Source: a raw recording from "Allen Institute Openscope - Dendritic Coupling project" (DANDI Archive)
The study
Awake head-fixed mice, free to run on a wheel, watched Gabor-patch sequences and natural movies whose familiar patterns were violated in later sessions. A dual-beam two-photon mesoscope filmed two depths of visual cortex at once.

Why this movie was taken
It is one of many recordings in the collection, not chosen for what it shows, and may be uneventful. Female mouse 655042 (Cux2-CreERT2;Camk2a-tTA;Ai93, 100 days old), primary visual cortex; GCaMP6f in layer 2/3 pyramidal neurons, brighter when calcium rises with activity. Left: nominal depth 51 µm, aimed at apical dendrites (may include upper somata). Right: 150 µm, aimed at cell bodies. A bright cell can ghost at the same spot in the other panel. Clip 0 to 50.27 s, 160 frames, about 0.3 s apart; scale not recorded. Forward movies: 'flower' 0.7-9.7 s, 'worms' 10.7-19.8 and 20.8-29.8 s, 'flower' 30.8-39.8 and 40.8-49.8 s, with 1 s blank screens between. Recorded running speed was 0 throughout. Motion-corrected and denoised by the authors; three raw frames (9.5 Hz) averaged per frame, so fast events are blurred; contrast fixed but set separately per panel.

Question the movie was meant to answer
How does activity at the dendrite-aimed and soma-aimed depths behave, and how are the two related, while the mouse views movies in their habitual direction?

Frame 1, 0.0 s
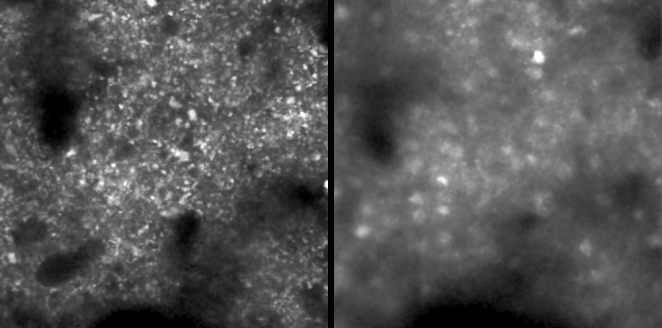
The tissue is layer 2/3 of mouse primary visual cortex, where pyramidal neurons extend apical tufts toward the brain surface. From other work, basal and perisomatic dendrites receive much of the feedforward visual drive, while superficial tufts receive more feedback and modulatory input. Back-propagating spikes can carry somatic activity up into the tuft, and local dendritic calcium events can occur without somatic firing. GCaMP6f reports the resulting calcium rises, so filming both depths asks whether dendrites and cell bodies rise together or separately during familiar movies.

The cortex is at a pre-movie moment, 0.7 s before 'flower' begins, in a stationary mouse. At the shallow depth, apical dendrites cut at many angles form a dense mesh of puncta and short segments; a few larger bright bodies near the centre may be thick dendrites or upper somata. At 150 µm, rounded cell bodies sit in diffuse neuropil fluorescence, and only a few stand out strongly. Dark gaps at both depths are probably blood vessels or their shadows, which exclude the indicator and block light.

One frame cannot separate current activity from high resting fluorescence or indicator expression, nor match a dendrite to its soma, so this serves as the reference state.

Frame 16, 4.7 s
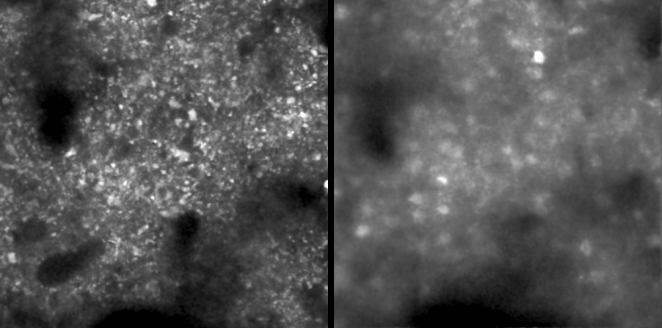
The two depths stay close to their pre-movie state through the first 4 s of 'flower', with no distinct calcium transient in any soma or dendrite and no clear population-wide response at movie onset. The few bright cell bodies at 150 µm and the brightest shallow bodies hold nearly steady for almost 5 s. A GCaMP6f transient from a brief spike burst usually decays within about a second, so their brightness probably reflects strong expression or high resting calcium rather than one recent burst; sustained firing or indicator saturation is less likely but not excluded.

This quiet does not mean the neurons ignore the movie. In other work, layer 2/3 pyramidal cells fire sparsely to natural scenes, and single spikes or brief dendritic events could be lost in the averaging, denoising and neuropil haze. Without a clear event at either depth, this stretch cannot test whether dendrites and somata are coupled.

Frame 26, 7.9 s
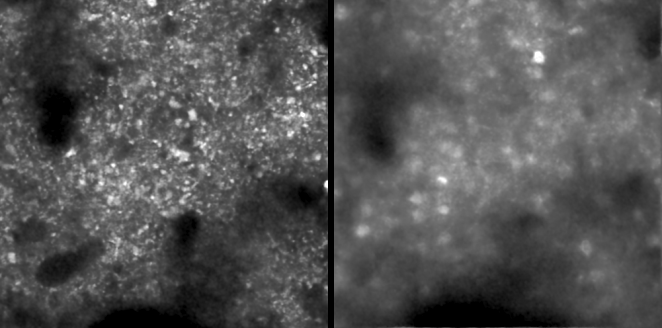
Layer 2/3 stays quiet through this later part of 'flower'. No soma at 150 µm and no dendritic segment at the shallow depth makes a rise that outlasts the frame-to-frame flicker, and the neuropil shows no clear shared surge. Dendrite-soma coupling therefore remains untested.

The brightest cell bodies have now held steady to within a few percent for nearly 8 s, which strengthens the case for high indicator content or resting calcium over recent bursts. GCaMP6f is normally kept out of the nucleus, so healthy somata should look like rings. Here nearly all somata at 150 µm look evenly filled; the larger dim soma near the lower vessel shadow is flat across its middle, with a central dip too slight to call a nucleus. In cultured neurons, GCaMP filling the nucleus goes with cell damage and disturbed calcium-channel function (PMC5904127), but filling cannot be read from this plane: scattered light from above and below blurs dim cells, and clipping hides the centre of the brightest one. The dimmer, unclipped somata should still show a transient more clearly than the brightest cell.

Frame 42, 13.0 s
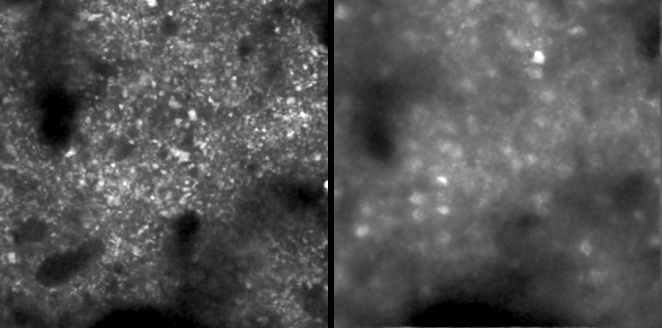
Layer 2/3 shows no visible calcium response at either depth as 'flower' ends, the screen goes blank and 'worms' starts. By 2.3 s into 'worms', no soma or dendritic segment has made a rise that stands out from flicker, and the neuropil shows no clear shared step at either transition. If the visual drive changed which cells fire, those changes were probably too sparse or small to see here, so dendrite-soma coupling remains untested.

The blank adds one useful clue. The brightest somata stay about as bright 0.7 s into it, when GCaMP6f should already have fallen appreciably if 'flower'-driven firing had been holding them up. That weakens sustained visually driven activity as the explanation and favours high indicator content or resting calcium. Ongoing spontaneous firing remains possible, and clipping in the most intense cell could hide a modest drop. The dimmer somata, where clipping is not a concern, are equally steady.

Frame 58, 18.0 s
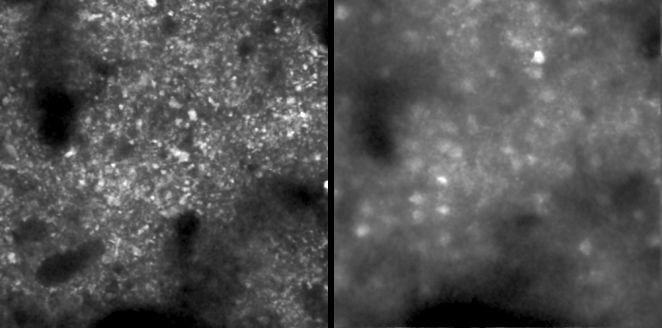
Layer 2/3 remains quiet from 2.3 to 7.3 s into 'worms'. No soma at 150 µm shows a calcium transient, and the neuropil makes no shared surge. A second movie with different content has therefore also failed to recruit visible activity so far, which fits sparse firing below what this averaged, hazy signal can reveal. It does not show that these neurons lack tuning to the movie.

The one directional change at the shallow depth is slow. A short, thick process beside the broad shadow leading to the large vessel gap has gained only about 3 to 4% over its surroundings since early in the clip, creeping up through the blank and the new movie alike. A GCaMP6f rise from a burst would be complete within a fraction of a second, so a creep lasting many seconds fits a slight focal change or residual slow noise better than firing; a slow drift in resting calcium is not excluded. No soma rises with it, so coupling remains untested.

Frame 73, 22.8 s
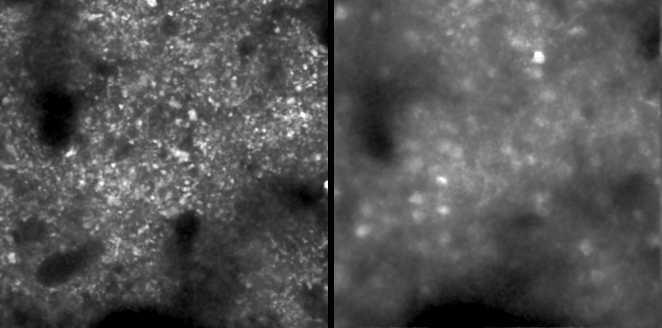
The layer 2/3 population stays quiet as the first 'worms' ends, the screen goes blank and 'worms' returns. Somata at 150 µm hold their brightness to within about 2%, no shallow dendrite makes a transient, and neither the offset at 19.8 s nor the onset at 20.8 s leaves a step in the neuropil. Two seconds into the repeat is long enough for GCaMP6f to have reported an onset burst.

A thin neurite near the deep plane's edge, opposite the large upper vessel shadow, stands out clearly here, but it has been visible since the start of the clip and is no brighter at 19.6 to 22.8 s than at 18.0 s. It is probably a dendrite or axon of a labelled pyramidal neuron running for a short way in the focal plane, and its lasting brightness reports indicator content or resting calcium, not a burst. In the shallow plane the thick process beside the broad vessel shadow keeps creeping upward, now about 4% above its early level, unbroken by the blank. Nothing here tests dendrite-soma coupling.

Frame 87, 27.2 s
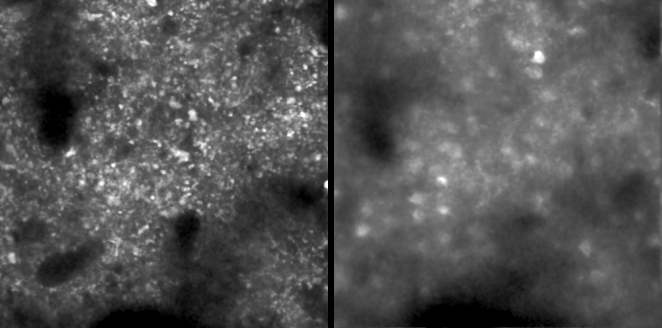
Layer 2/3 remains quiet from 2.0 to 6.4 s into the repeated 'worms'. The somata at 150 µm, including the dim ones that should report a transient best, hold their brightness, and no shallow dendrite makes a transient. Over much the same stretch of the first showing the population was also quiet, and the few-percent wavering of individual spots does not repeat between the two showings any better than it does between different movies. The second pass therefore reveals no stimulus-locked response; sparse or brief firing could still escape detection.

The edge neurite at 150 µm keeps the steady brightness it has had since the start, as expected of a labelled process lying in the plane. The thick shallow process beside the vessel shadow continues its slow gain, to about 6% above its early level. That climb has ignored every movie boundary, which further favours a slow focal change over firing. Dendrite-soma coupling remains untested.

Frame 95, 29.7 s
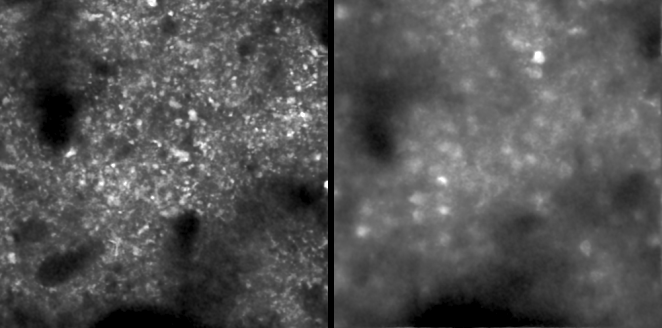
Layer 2/3 remains quiet through the end of the repeated 'worms'. Between 27.2 and 29.7 s the somata at 150 µm, bright and dim alike, hold their brightness to within about 2%, and no shallow dendritic segment makes a transient. Neither pass of this movie has therefore evoked a population response. In other work, running raises pyramidal-cell visual responses in mouse V1 (PMC5030095), so a stationary mouse should respond less. Standing still does not by itself explain silence, however: in another recording of this mouse, two days earlier, dozens of dendritic segments and somata brightened by more than 20% while it stood still watching forward movies. A lower activity state, unresponsive indicator or poorer optical contrast may be added here, and the frames cannot choose among them.

A fine oblique process among the deeper somata, probably a dendrite, looks slightly sharper around 28.5 to 28.8 s and softer by 29.7 s. That change is too small to separate from flicker or slight focal movement. The edge neurite is unchanged in character. Dendrite-soma coupling remains untested.

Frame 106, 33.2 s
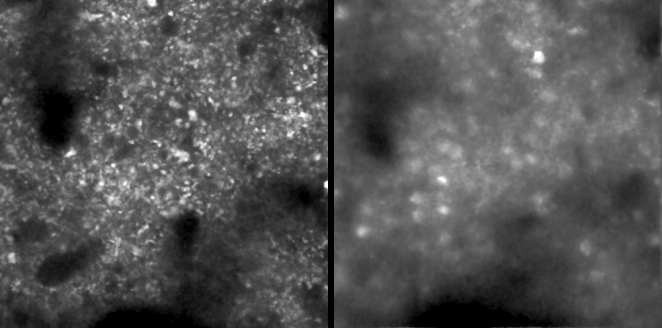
Layer 2/3 shows no visible response as 'worms' gives way to the blank and 'flower' returns. From 29.7 to 33.2 s, which takes in the whole blank and the first 2.4 s of 'flower', the somata at 150 µm keep their brightness, and neither the shallow dendrites nor the neuropil makes a transient. The first 'flower' onset was equally quiet, so neither the return of a movie seen about 20 s earlier nor the change of content recruits a detectable population signal. Sparse or brief firing could still be missed.

The thick shallow process beside the vessel shadow is now at its brightest so far, about 7% above its early level after some 25 s of gradual gain. It looks more level and continuous as well as brighter, which suggests that a slightly different slice of it has come into focus; slow calcium accumulation is less likely but not excluded. The edge neurite at 150 µm, visible from the start, is slightly softer by 33.2 s, a change too small to call a calcium decay. Neither tests dendrite-soma coupling.

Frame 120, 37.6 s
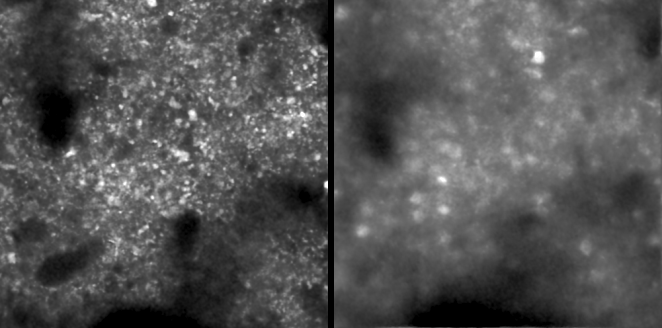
Layer 2/3 remains quiet from 2.4 to 6.8 s into the second 'flower'. At 150 µm the bright and dim somata keep their brightness, and no shallow dendrite makes a transient. Much the same part of the first showing was also quiet, so repeating this movie, like repeating 'worms', reveals no reproducible response. The thick shallow process that had slowly brightened now loses about half of that gain over several seconds, slower than GCaMP6f should clear after a burst, and it turns during 'flower' without a matching stimulus event.

The neuropil at both depths stays within 1% overall, which argues against a large synchronous calcium surge in this stationary mouse. In other work, membrane potentials of layer 2/3 cells can fluctuate together during quiet wakefulness while spiking stays sparse. Such subthreshold changes would probably leave little GCaMP6f signal, so calcium silence here does not mean synaptic silence.

A small bright point with fine processes among the deeper somata looks a little crisper around 35.4 to 36.0 s and softer by 37.6 s, too slight to count as a calcium event. Dendrite-soma coupling remains untested.

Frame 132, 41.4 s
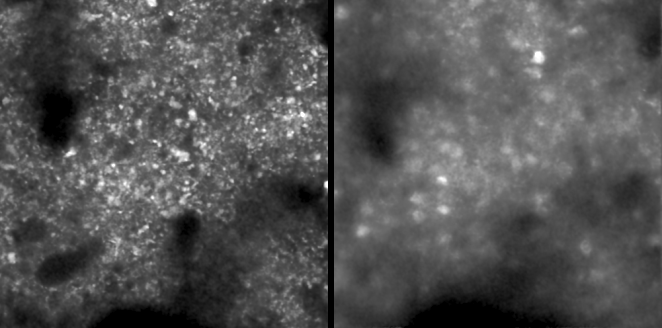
Layer 2/3 stays quiet as the second 'flower' ends, the blank passes and 'flower' begins again. The somata at 150 µm, including the dim cells near the brightest one, keep their brightness through both transitions, and no shallow dendritic segment makes a transient. The thick shallow process beside the vessel shadow goes on fading, back to within about 1 to 2% of its early level, straight through the offset, blank and onset. The current frame is only 0.6 s into this third showing, so it tests just the earliest part of an onset response. Any drive from the immediate repeat is so far too sparse or weak to see.

The edge neurite at 150 µm is somewhat more distinct at 41.4 s than at 37.6 s, by only 1 to 2% of its brightness. The motion-corrected border of that plane also shifts over this interval, so slight movement near the edge could explain the change; a small calcium rise remains possible. With no traced soma and no matching dendritic rise, coupling remains untested.

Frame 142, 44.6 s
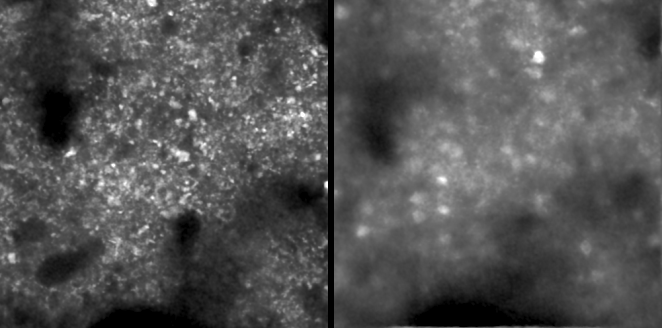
Layer 2/3 stays quiet from 0.6 to 3.8 s into the third 'flower', so the onset window that had only just opened in the last frame is now covered. GCaMP6f would normally peak within a few hundred milliseconds of a burst, yet the bright and dim somata at 150 µm keep their brightness to within about 2 to 3%, and no shallow dendritic segment makes a rise that outlasts flicker. The immediate repeat therefore produces no visible population response. Because the first showing was equally quiet, this cannot reveal adaptation or facilitation across repeats.

The edge neurite at 150 µm looks no brighter, and perhaps slightly softer, by 44.6 s, while the motion-corrected border of that plane shifts again from about 43.0 s. Slight brain movement, perhaps from posture or breathing even without running, is a simpler explanation for its small changes than calcium entry. Dendrite-soma coupling remains untested.

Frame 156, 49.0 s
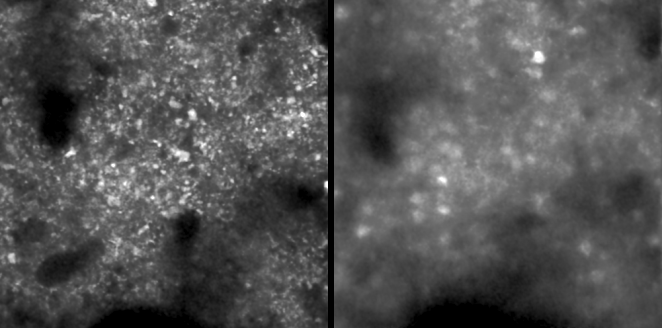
Layer 2/3 remains quiet from 3.8 to 8.2 s into the third 'flower'. The somata at 150 µm, including the dim pairs beside the two bright cells, hold their brightness to within about 3%, and no shallow dendritic segment makes a transient. With this showing nearly over, none of the three 'flower' or two 'worms' presentations has evoked a visible response. Sparse firing alone fits less well with each repeat: in other work, layer 2/3 cells in awake mice answer natural movies with sparse but well-timed firing episodes (PMC8397750), so at least a few of the many labelled cells would be expected to flash over five showings. Unusually low activity, or an indicator or focal plane reporting activity poorly, must be considered too.

Neither strong synchronous firing nor large, prolonged dendritic calcium spikes spread across the tufts are evident, though small events in single branches or cells could be hidden by averaging and haze. A few somata gain or lose 1 to 2% gradually over several seconds, too small and slow to call firing. Joint silence at two depths is not evidence of coupling, which remains untested: that would need events in dendrites and somata matched to the same neurons.

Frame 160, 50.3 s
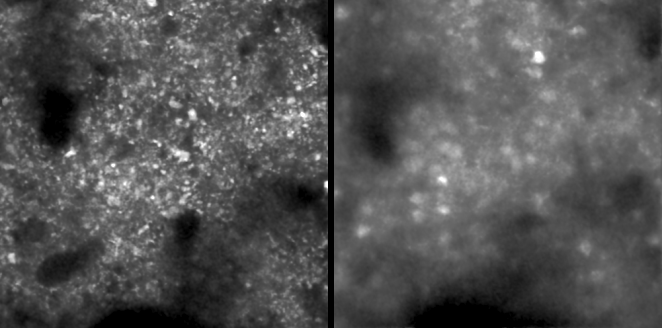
Layer 2/3 ends the clip as quiet as it began. From 49.0 to 50.3 s, which takes in the end of the third 'flower' and the first 0.5 s of blank, the somata at 150 µm, both the bright cells and their dim neighbours, hold their brightness. No shallow dendritic segment rises beyond flicker. Half a second of blank is enough for a brisk offset response to start, though not for a slow or delayed one.

Across all five presentations, no spot at either depth changed by more than about 3% within a second. By contrast, this mouse two days earlier, while standing still, and another mouse stationary throughout similar movies both showed many somata and dendrites brightening by 50 to over 100%. Familiar movies and standing still therefore cannot be the whole cause. The network may have been in an unusually inactive state, or indicator condition, focus or haze may have hidden its firing; brain state and indicator health are not reported here. The clip leaves the dendrite-soma relationship open: it shows neither shared nor independent events. Testing coupling would need neuropil-subtracted traces from active cells and dendrites, with branches traced to their somata.

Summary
Layer 2/3 pyramidal neurons combine visual drive, arriving mainly near the soma, with feedback onto superficial tufts. In other work, back-propagating spikes can raise tuft calcium together with somatic calcium, whereas local dendritic events need no somatic firing. GCaMP6f reports these calcium rises.

Here, neither depth showed a calcium transient. The cells were quiet before the first movie (0.0 s), and no onset response appeared in the first 'flower' (0.7-9.7 s). Two 'worms' showings (10.7-29.8 s), two more 'flower' showings (30.8-49.8 s) and the blanks brought no change larger than about 3% within a second in any spot, and less than 1% in the field as a whole. The brightest somata stayed bright throughout, including during blanks, which favours high indicator content or resting calcium over stimulus-driven firing. A neurite at the edge of the 150 µm plane was visible from the first frame and showed no event. The largest change was a slow gain of about 7% in one short shallow process, peaking near 33 s and gone by about 43 s, too slow for firing and unrelated to the movies.

This silence is unusual. The same mouse two days earlier, while standing still, and another mouse stationary throughout similar movies showed many dendrites and somata brightening by 50 to over 100%. Sparse firing in a stationary mouse is therefore not a sufficient explanation. An unusually inactive state, unresponsive indicator or poor optical contrast remain possible.

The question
The movie answers partly how each depth behaves, and not at all how they are related. At both depths, fluorescence stayed near its starting level during familiar forward movies: frames at 0.0, 13.0, 29.7, 41.4 and 50.3 s show largely the same bright somata and dendritic mesh. The small wavering did not repeat between showings of the same movie. This argues against large activity, whether shared across many cells or confined to a well-resolved soma, unless the indicator or optics failed to report it. Somatic rises of about 8% and thin-dendrite rises of about 12% lasting a second would have stood out if the denoising kept them; smaller or briefer events could have been missed. With no secure event at either depth and no dendrite traced to its soma, the movie shows neither coupling nor independence. The two planes share whole-field flickers of a few tenths of a percent, but shared optics or movement can produce these, so they are not coupling. Neuropil-corrected traces from matched, active dendrites and somata are needed.

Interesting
1. The complete lack of transients contrasts with the same mouse two days earlier. A deep lull in cortical activity, a weakly responsive indicator, or a blurred imaging plane could cause it. Artificially blurring the earlier recording still leaves rises above 80%, so soft focus alone is an unlikely explanation. The rest of this session, pupil size and the undenoised frames would separate these.

2. In the shallow plane, a short thick process beside the broad vessel shadow brightened slowly from about 13 to 33 s and faded by about 43 s, changing shape as it did so. A slight focal change is more likely than calcium, with moderate confidence. A calcium-independent structural label or z-drift estimates would test this.

3. Most somata at 150 µm look evenly filled, whereas many somata in the earlier recording of this mouse look ring-like. GCaMP6f entering the nucleus would suggest unhealthy cells and blunted transients, but haze and, in the brightest cell, clipping could hide a nuclear gap. Confidence is low. A sharp z-stack with unclipped intensity would decide.

